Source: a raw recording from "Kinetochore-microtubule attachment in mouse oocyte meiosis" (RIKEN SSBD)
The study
The authors ask how the stability of attachments between kinetochores and spindle microtubules is regulated in space and time during meiosis I in mouse oocytes, including the roles of kinases and of the phosphatase PP2A.

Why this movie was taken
It is one of several recordings of oocytes expressing different PP2A regulatory subunits (B56, B55 or PR72), each fused to three mEGFPs, apparently so that their localisation can be compared. This oocyte expresses the B56 fusion (subunit named from the folder and file). No drug or other treatment is stated. Left panel: fluorescence, a maximum projection of 17 planes 1.5 µm apart; green is 3mEGFP-B56, magenta is H2B-mCherry (chromosomes), and overlap looks white. Right panel: transmitted light, middle plane only. There are 66 frames about 15 min apart, 0 to 976 min; 0.068 µm per pixel, each panel about 30 µm wide. The meiotic stage at the first frame is not recorded. Depth is lost in the projection. Images are smoothed, gamma 0.8, with one fixed contrast per channel for this movie alone, so brightness cannot be compared between movies and a weak channel may show mostly background. Bleaching is uncorrected. Jumps of the whole field are probably microscope re-centring.

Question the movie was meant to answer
Where is the B56 fusion relative to the chromosomes, and does its distribution or intensity change over time?

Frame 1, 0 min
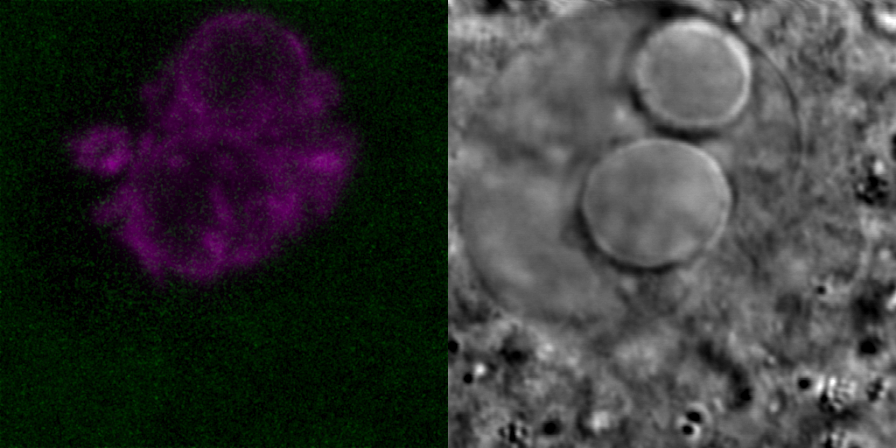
This is a fully grown mouse oocyte in which homologous chromosomes, paired as bivalents, will be separated in meiosis I. After the nuclear envelope breaks down, microtubules assemble into a spindle and capture kinetochores. Kinases such as Aurora B/C destabilise attachments by phosphorylating kinetochore proteins. PP2A opposes them, and its B56 subunits direct it to substrates; in other work, BubR1 recruits PP2A-B56 to kinetochores. This recording asks where 3mEGFP-B56 sits relative to the chromosomes, and when.

For now the oocyte is still in prophase arrest, with its nucleus (the germinal vesicle) intact. In transmitted light, a smooth, granule-free nucleoplasm about 23 µm across is bounded by a thin envelope, with two large nucleoli inside and organelle-rich cytoplasm outside. H2B-mCherry shows chromatin not yet condensed into separate bivalents: it wraps both nucleoli as diffuse shells with denser clumps, probably heterochromatin, and one clump lies apart. Chromatin surrounding the nucleoli is typical of oocytes competent to resume meiosis.

B56 is dim and forms no foci on chromatin, but its haze is clearly weaker in the nucleus, at about 40% of the displayed cytoplasmic level. The envelope is therefore probably keeping most of the fusion out, so it could not yet reach the chromosomes. The dimness may also mean that the fusion is still accumulating, if expression began recently.

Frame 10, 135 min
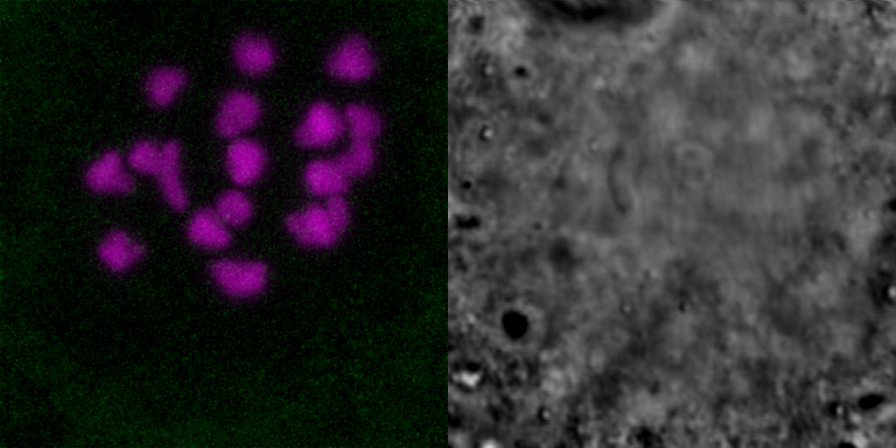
The oocyte has resumed meiosis and entered prometaphase I. By 15 min the envelope and both nucleoli are gone, and the chromatin has condensed into a compact, bright clump, as expected when Cdk1 activation disassembles the nucleus. The outlying chromatin stays apart at the edge of the clump at first.

The clump then loosens from about 45 min, and by 90–120 min bivalents are individualised, spreading over roughly 20 µm as compact or bent bodies; by 135 min most can be told apart. In other mouse oocytes, microtubules organise into a ball and push chromosomes outward before bipolarity is established. That probably drives this spread, though microtubules are unlabelled. The bivalents do not yet form a metaphase plate.

B56 floods the former nuclear area as soon as the envelope opens: at 15 min the haze there is nearly as bright as in the surrounding cytoplasm, against about 40% before breakdown, which supports nuclear exclusion during arrest. From 30 min the haze is again weaker around the chromosomes although no envelope remains, probably because the region where the spindle assembles is poor in organelles and the cytoplasm is uneven. B56 shows no kinetochore foci, so any recruitment is below detection.

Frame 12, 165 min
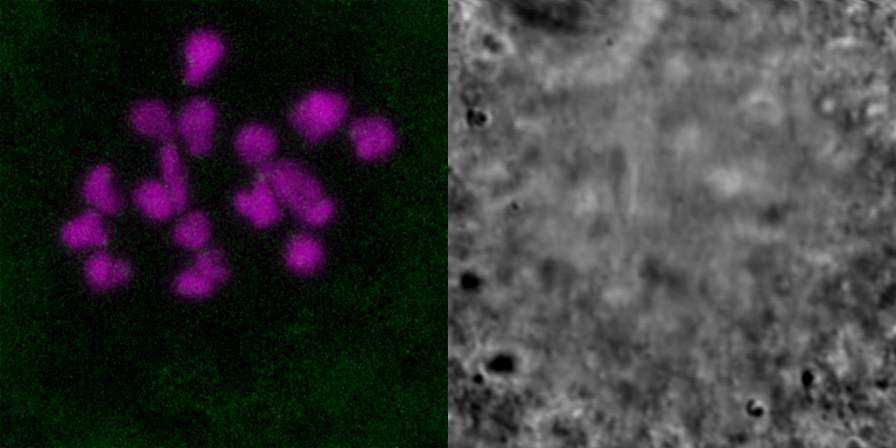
The oocyte remains in early prometaphase I, with bivalents still changing position and no metaphase plate. They rearrange between successive frames, some gathering in a cluster and others turning, while the group stays about 20 µm across. This fits bivalents being moved by microtubules before stable biorientation, although motor-driven forces on the arms and kinetochore attachments cannot be told apart here.

The first hint of local B56 enrichment appears at 150–165 min: faint specks sit at the edges or tips of several bivalents, including the outlying one and the central group, and outnumber those in the space around the chromosomes. Centromeres of mouse chromosomes lie near one chromosome end, so these positions suit kinetochores or pericentromeres. If real, the specks could mark PP2A-B56 beginning to oppose Aurora B/C there. They are barely above noise, and no kinetochore marker confirms them, so they need to persist.

The B56 haze remains weaker in the organelle-poor region around the chromosomes, consistent with a cytoplasmic background partly associated with, or emitted by, organelles.

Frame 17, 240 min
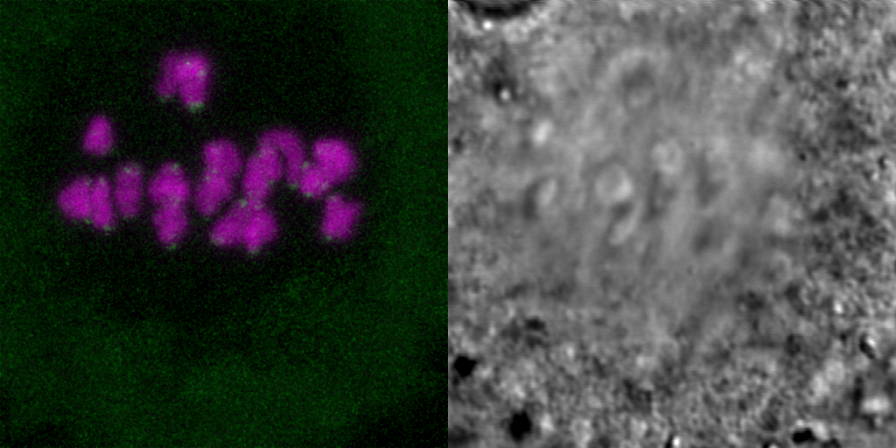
The oocyte is moving through prometaphase I toward chromosome alignment, and B56 is becoming detectable at likely kinetochores. From about 195 min many bivalents elongate and turn roughly parallel, and by 240 min most form a band about 20 µm long and 8 µm deep. This suggests a spindle becoming bipolar, with its axis across the band and homologous centromeres pulled toward opposite poles, though microtubules are unlabelled. Alignment is incomplete: one chromatin group stays well outside the band and a small body lies just off it.

The B56 specks, doubtful at 165 min, recur from 195 min and become clearer and more numerous by 240 min, mostly at bivalent tips and edges, with some bivalents marked at both ends. They stand out where the surrounding haze is weak, favouring recruitment over a general rise. PP2A-B56 probably builds up there to counter Aurora B/C as attachments form, although attachment stability is not measured. The off-band group also carries foci, so B56 accumulation does not require alignment.

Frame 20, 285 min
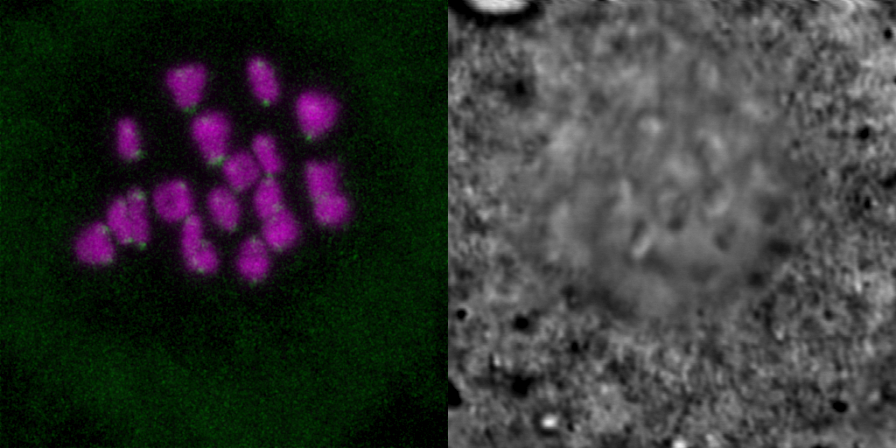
The oocyte remains in prometaphase I, and the band at 240 min was not a stable metaphase plate. It opens progressively: a bent bivalent rises from it by 255 min and seems to be a separate compact body by 270 min. By 285 min the bivalents occupy a group about 19 by 15 µm, with roughly 18–20 bodies distinguishable, close to the 20 bivalents expected.

A belt of chromosomes around the spindle, known from other mouse oocytes, would look like this if the spindle tilted toward the viewer. The shorter, rounder profiles and rounder organelle-poor zone fit that, but projection cannot exclude real dispersal through unstable attachments. My earlier reading of progress toward alignment was therefore too firm.

B56 foci persist through this rearrangement and keep brightening, with about 40 now detectable. That is close to two per bivalent, and many bivalents carry one at each end, as expected if both homologues' kinetochore or pericentromere regions recruit the fusion. The two ends often differ in brightness. Differences in attachment might explain this, as might depth or orientation.

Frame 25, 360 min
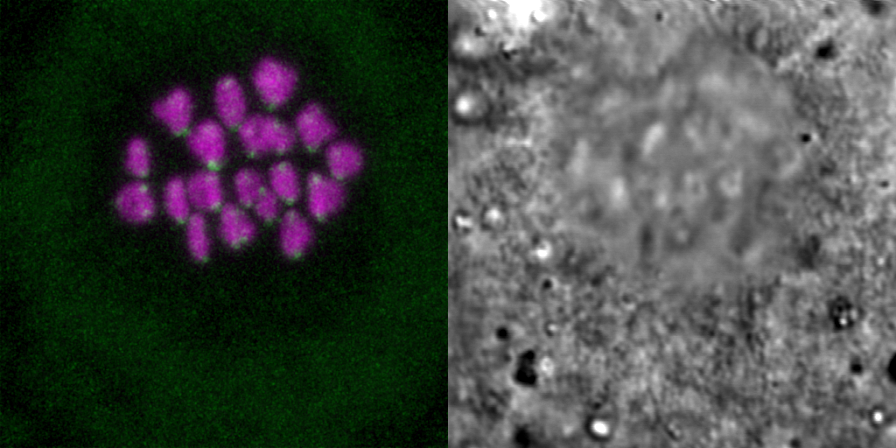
The oocyte is in late prometaphase I or already metaphase I; its bivalents are becoming more orderly without forming a compact plate in this view. Between 285 and 360 min the group tightens modestly, from about 19 by 15 to 17 by 14 µm. About 19 bodies can be distinguished, with no sign of homologue separation. Neighbours still shift, but most elongated bivalents now lie roughly parallel, as expected if a shared bipolar spindle axis orients them. Their spread along that axis could mean a chromosome belt viewed obliquely, or incomplete congression.

B56 remains in discrete foci at bivalent ends, often both, and these level off in brightness from about 300 min. One central bivalent keeps a bright focus at the same end throughout, so local recruitment is sustained, probably at its kinetochores.

A second, weaker pool now appears: B56 outlines the whole bodies of the bivalents, nearly doubling there between 285 and 360 min while H2B stays level and the surrounding haze changes little. PP2A-B56 is therefore probably binding chromatin as well as kinetochores. In other cells the Cdk1-dependent scaffold RepoMan recruits PP2A-B56 to chromosomes in prometaphase (PMC4703885); that is one candidate here.

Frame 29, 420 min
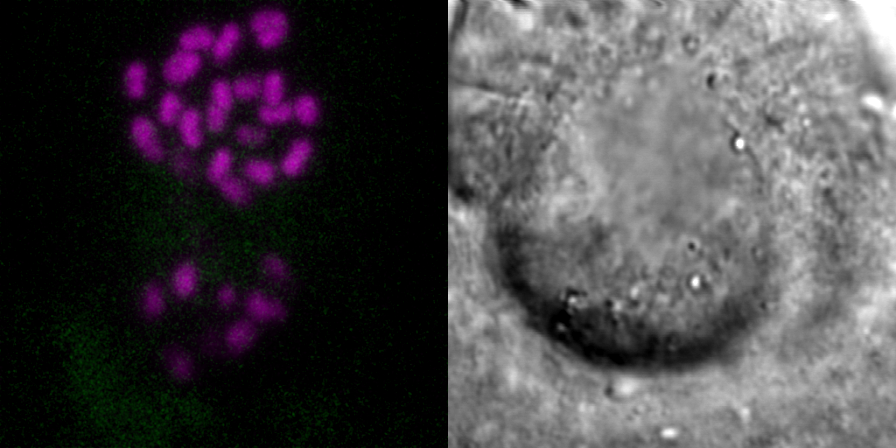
The oocyte has entered anaphase I, and homologous chromosomes are now separating. About 20 bivalents remain intact at 390 min; by 405 min they have become roughly 35-40 smaller, rod-like bodies, as expected once separase cleaves arm cohesin and each homologue leaves as a sister pair. By 420 min there are two groups about 14 µm apart, one of about 20 bodies and a dimmer, incompletely seen one, probably partly outside the imaged depth. In transmitted light a curved boundary about 19 µm wide now surrounds the dimmer group. It is probably a bulge of the forming first polar body, although which set is being expelled is not certain. So abrupt a separation suggests that the bivalents were already bioriented on a metaphase belt.

B56 leaves both chromosomal sites. The foci dim slightly by 390 min, before visible separation, then fall to about half their peak contrast at 405 min, when roughly two dozen weak ones remain; the coat over the chromosome bodies drops with them. Neither is convincing at 420 min. Falling Cdk1 activity, checkpoint silencing and loss of BubR1 or Sgo2 could each release it. The cytoplasmic haze persists at 405 min, so the early loss is local; its drop at 420 min may be a focus shift.

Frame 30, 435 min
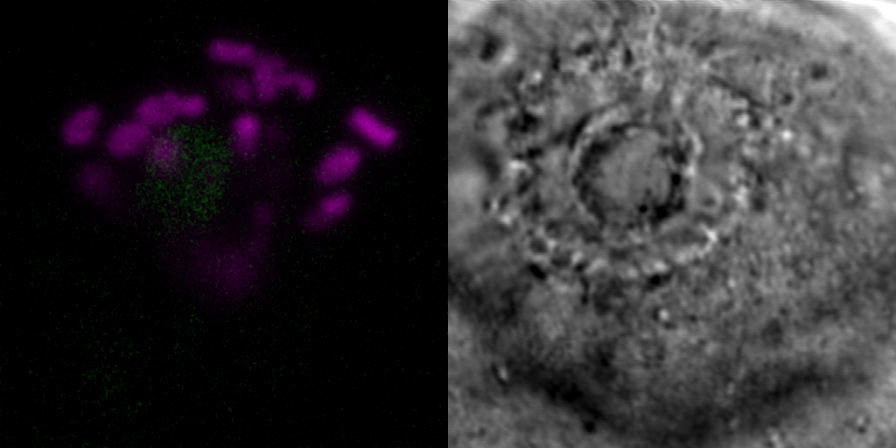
The oocyte is probably in late anaphase I or telophase, with cytokinesis under way. One set of separated chromosomes has fanned into an open arc about 23 µm wide, and other chromatin lies blurred and dim nearby, probably the sister set at another depth. The cytoplasmic B56 haze, strong until 405 min, is almost absent from the imaged volume, so the view has probably moved out of the main oocyte cytoplasm. The arc may therefore be the polar-body set, with the oocyte's set out of focus. In transmitted light, a new ring about 8 µm across sits inside the arc. If the division axis now points toward the viewer, this could be the narrowing neck between oocyte and polar body, but a vesicle remains possible, and extrusion cannot be confirmed.

B56 gives no foci at the chromosome ends. Instead, a diffuse patch 6–7 µm across appears within the ring, mostly off the chromosomes. Midzone microtubules viewed end-on might explain it: in cultured cells KIF4A and PP2A-B56 act at the anaphase central spindle (PMC7108865), and in worm oocytes B56 concentrates there in anaphase I (PMC7787666). Trapped cytoplasm would look similar, so persistence or narrowing to a midbody would help decide.

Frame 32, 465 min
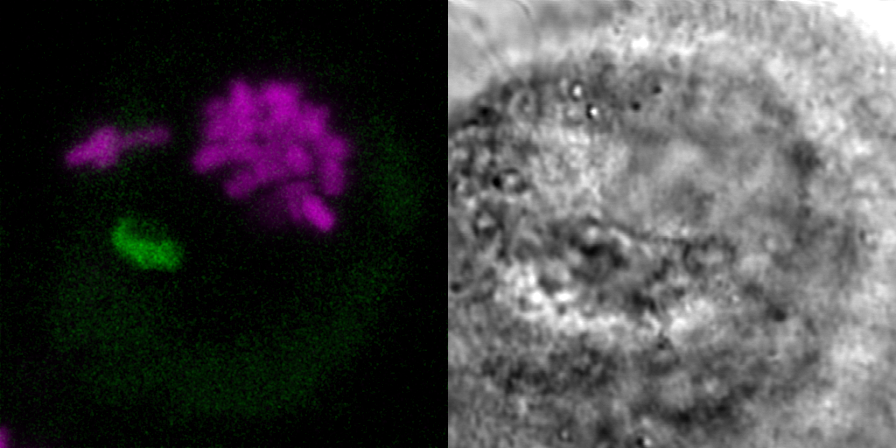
The oocyte appears to be finishing meiosis I, and B56 is concentrating at what is probably the midbody. The diffuse B56 patch condenses by 450 min into a much brighter, curved band, which at 465 min is about 5 by 2 µm and carries no H2B. That favours midzone material over trapped cytoplasm: a contracting furrow would bundle midzone microtubules into such a band, though tubulin is unlabelled. PP2A-B56 might there counter kinases that control abscission.

Two chromosome sets with different shapes come into view in turn. At 450 min an open arc is in focus while other chromatin is only a dim blur; at 465 min a tight cluster about 10 µm across, with rod-like bodies distinguishable, is in focus instead. The cytoplasmic B56 haze returns around the cluster, whereas it was almost absent around the arc. The simplest reading is that the view moved in depth from the polar-body set to the oocyte's set, rather than that one arc collapsed into a cluster within 15 min; projection prevents certainty. Both sets stay condensed, as expected when oocytes pass to meiosis II without an interphase, and neither carries clear B56 foci. A separate elongated group nearby could belong to the polar-body set.

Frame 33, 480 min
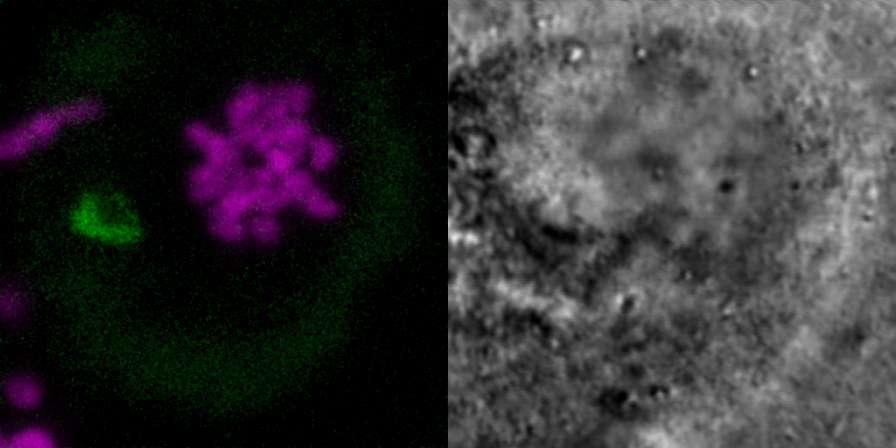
The oocyte appears to be moving from meiosis I exit toward assembly of a second spindle, while B56 stays at the probable midbody. The main chromosome cluster is still about 10 µm across but has loosened into a rosette, with separate condensed bodies projecting from its edge and gaps inside. Microtubules rebuilding around sister-chromatid pairs could produce this, although tubulin is unlabelled and a changed viewing angle may contribute. No B56 foci mark these chromosomes, so renewed kinetochore recruitment is not yet detectable.

The B56 band has become a cup about 5 µm long, with a bright curved rim and weaker signal inside. Its persistence for three frames supports a midzone or midbody structure. Mouse oocytes are known to build an unusual midbody whose ring carries a cap bulging toward the polar body in early telophase I (PMC10602078), and a cup-shaped B56 body would suit that, though a ring seen obliquely would look similar. The elongated chromatin group and several rounder bodies now lie on the B56 side, away from the rosette. Some may belong to the polar body, but no boundary identifies it.

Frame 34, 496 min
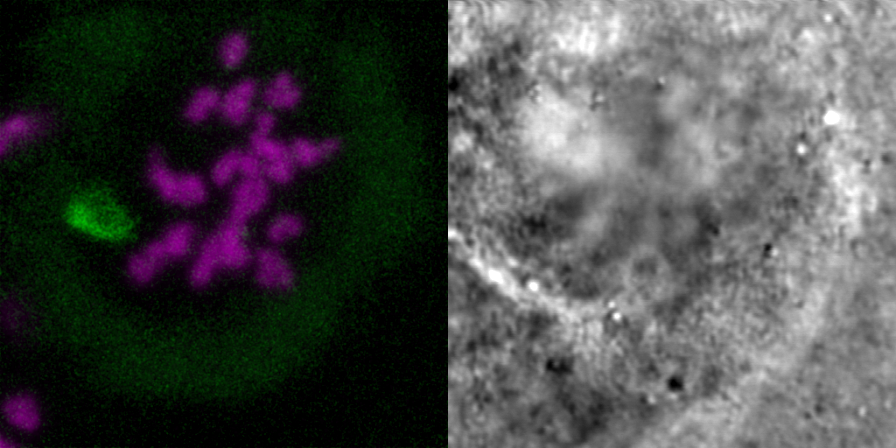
The oocyte is probably entering prometaphase II, because the chromosome rosette has opened abruptly without decondensing. In about 15 min it expands from roughly 11 µm across to about 18 by 15 µm, and rods and bent bodies now lie apart with H2B-free gaps between them. The dispersal resembles the spread at 90–120 min in meiosis I, so newly formed microtubules are probably pushing and pulling sister-chromatid pairs before they biorient. Tubulin is unlabelled, and a tilted view could exaggerate the change.

B56 shows no convincing kinetochore foci. One faint speck beside a chromosome in the group's lower part could be renewed recruitment, but needs to persist. The strong B56 structure remains about 5 µm long and H2B-free, now filled rather than cup-like, favouring a lasting spindle remnant or midbody over an open ring.

A sharp curved boundary now separates some outlying chromatin from the main group in transmitted light. It may be the oocyte–polar body interface, although only the middle plane is seen.

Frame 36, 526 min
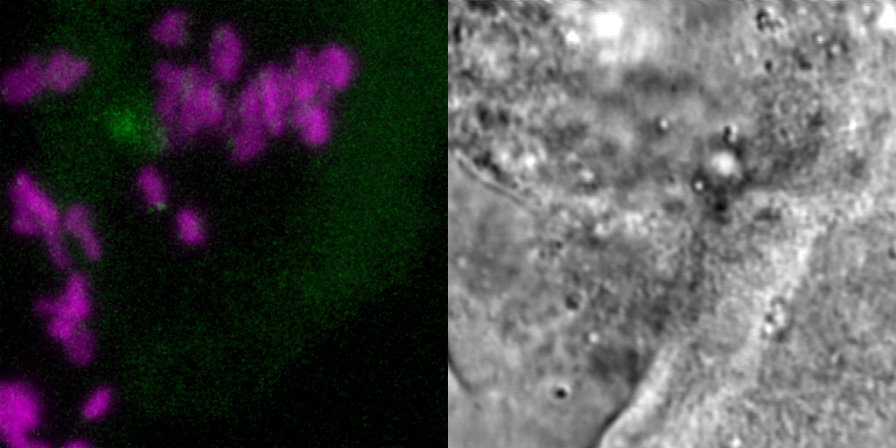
The oocyte is probably progressing through prometaphase II, with chromosomes regrouping as microtubules gain more organised attachments. They form a loose, partly ring-like group at 511 min, then by 526 min most gather into a band about 13 by 7 µm, while two bodies remain several micrometres away. This suggests incomplete congression on a second spindle. The band could also reflect a changed view, and the similar one at 240 min reopened, so I would not call it a metaphase II plate.

The presumed midbody is starting to lose B56, gradually: its displayed peak above background falls by about a quarter between 496 and 511 min and by about a third by 526 min, when it is a more diffuse patch about 4 µm long. Midzone disassembly could explain this, though movement out of focus remains possible.

Faint B56 specks appear on several chromosomes at 511 min, and one marks the tip of an off-band body at 526 min. Kinetochore recruitment may be resuming, perhaps where attachments are immature.

Separate chromatin lies beyond the curved boundary seen in transmitted light, strengthening its assignment to the polar body.

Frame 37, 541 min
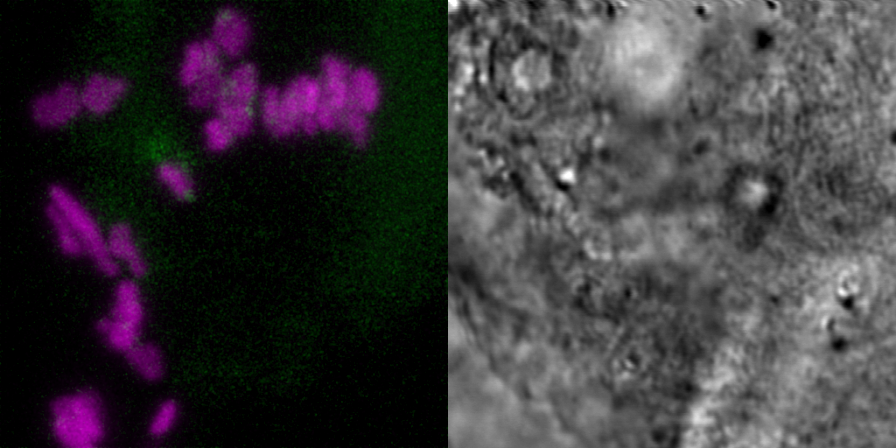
The oocyte appears to remain in prometaphase II, with microtubules still sorting its chromosomes. The main group has divided into a compact row about 8 µm long and a looser cluster at one end, so the band at 526 min was not a settled plate. One of the two off-band bodies is no longer separate and may have joined the loose cluster. The other stays unaligned, having shifted 1–2 µm relative to its neighbours.

B56 still marks the same tip of this unaligned chromosome, which strengthens the case for renewed kinetochore recruitment. A few faint specks also lie in or beside the loose cluster, while the compact row has none as clear. Recruitment could be favoured where attachments are immature, but overlap in projection could hide foci in the row.

The probable midbody's B56 patch is fainter and more diffuse, continuing its loss. The presumed polar-body chromosomes stay condensed and keep their arrangement. Several very faint specks lie on them too, more than in the space around them, so recruitment may not be confined to the oocyte's set.

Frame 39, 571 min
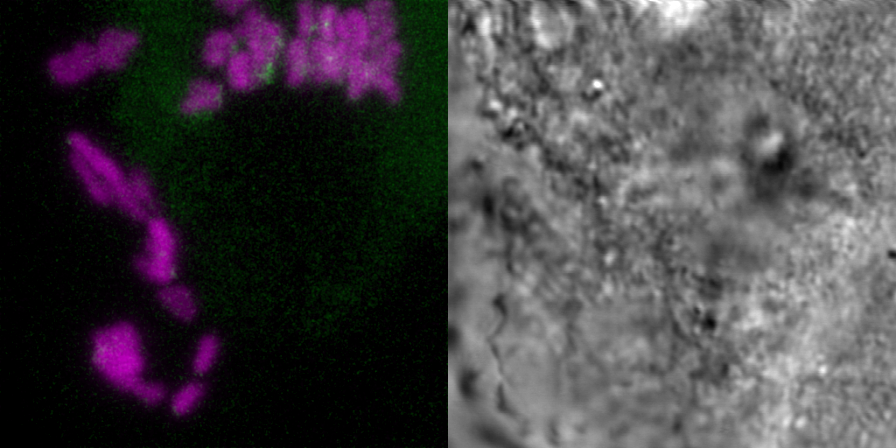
The oocyte remains in prometaphase II, with microtubules still gathering stragglers. The unaligned chromosome appears to move about 2 µm toward the loose cluster by 556 min, as judged against the polar-body chromosomes, then stays at its edge. Capture and partial congression probably explain this, although crowding makes its identity uncertain. Meanwhile the row thickens from about 4 µm to at least 6 µm, with its far side leaving the view, so it is not a settled plate. Rearrangement or spindle tilt could both contribute.

B56 recruitment is becoming more convincing. At 571 min a bright focus marks the cluster's edge facing the row, and smaller specks occur within the row. My earlier contrast between cluster and row was therefore too strong, and alignment does not clearly dictate recruitment.

The presumed midbody's residual patch persists beside the straggler at 556 min, then is barely distinguishable from haze. The polar-body chromosomes stay condensed and largely unchanged, and small B56 foci recur on them in successive frames, including one at a chromosome edge and one in the large clump. Their kinetochores or pericentromeres therefore probably recruit B56 too, but more weakly than the oocyte's.

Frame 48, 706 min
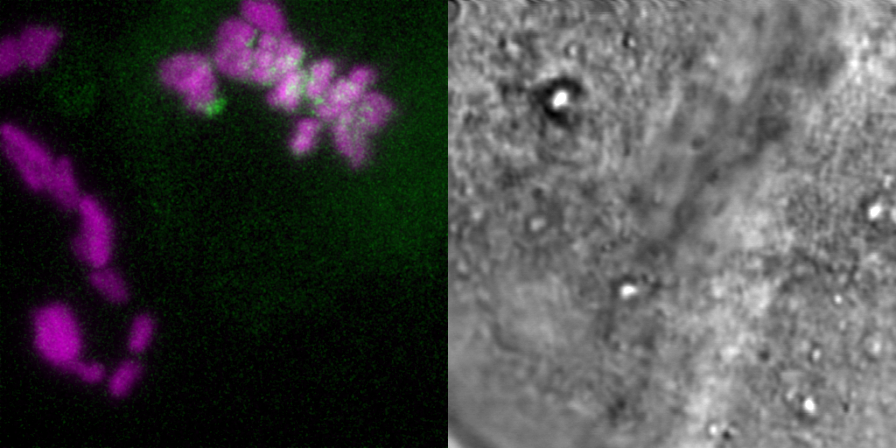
The oocyte is probably in late prometaphase II, with its second spindle gathering most chromosomes near the equator without stably aligning all of them. Row and cluster join into one band by 601 min, and the edge straggler is no longer distinct by 616 min. The band loosens to about 8 µm deep at 631 min, then narrows to about 5 µm along much of its length at 706 min. A chromatin group at one end and a small body beside it remain off-axis. Faint streaks crossing the band in transmitted light could be spindle fibres, though a cell interface is possible.

B56 now forms repeated, brighter foci along the band's middle, where sister centromeres would lie, probably at kinetochores or pericentromeres, perhaps through BubR1 or Sgo2. Around them B56 also spreads over the chromosome bodies, nearly as deep as the H2B band, and this coat strengthens by about half from 601 to 706 min while H2B rises little. One of the brightest foci, on the off-axis group, would suit immature attachment, but aligned chromosomes clearly recruit B56 too.

The polar-body chromosomes stay condensed in the same arrangement. Their small foci, still present at 601–616 min, fade from 631 min and are almost gone by 706 min, while the oocyte's strengthen. The polar body may be losing B56, its recruiters or M-phase kinase activity.

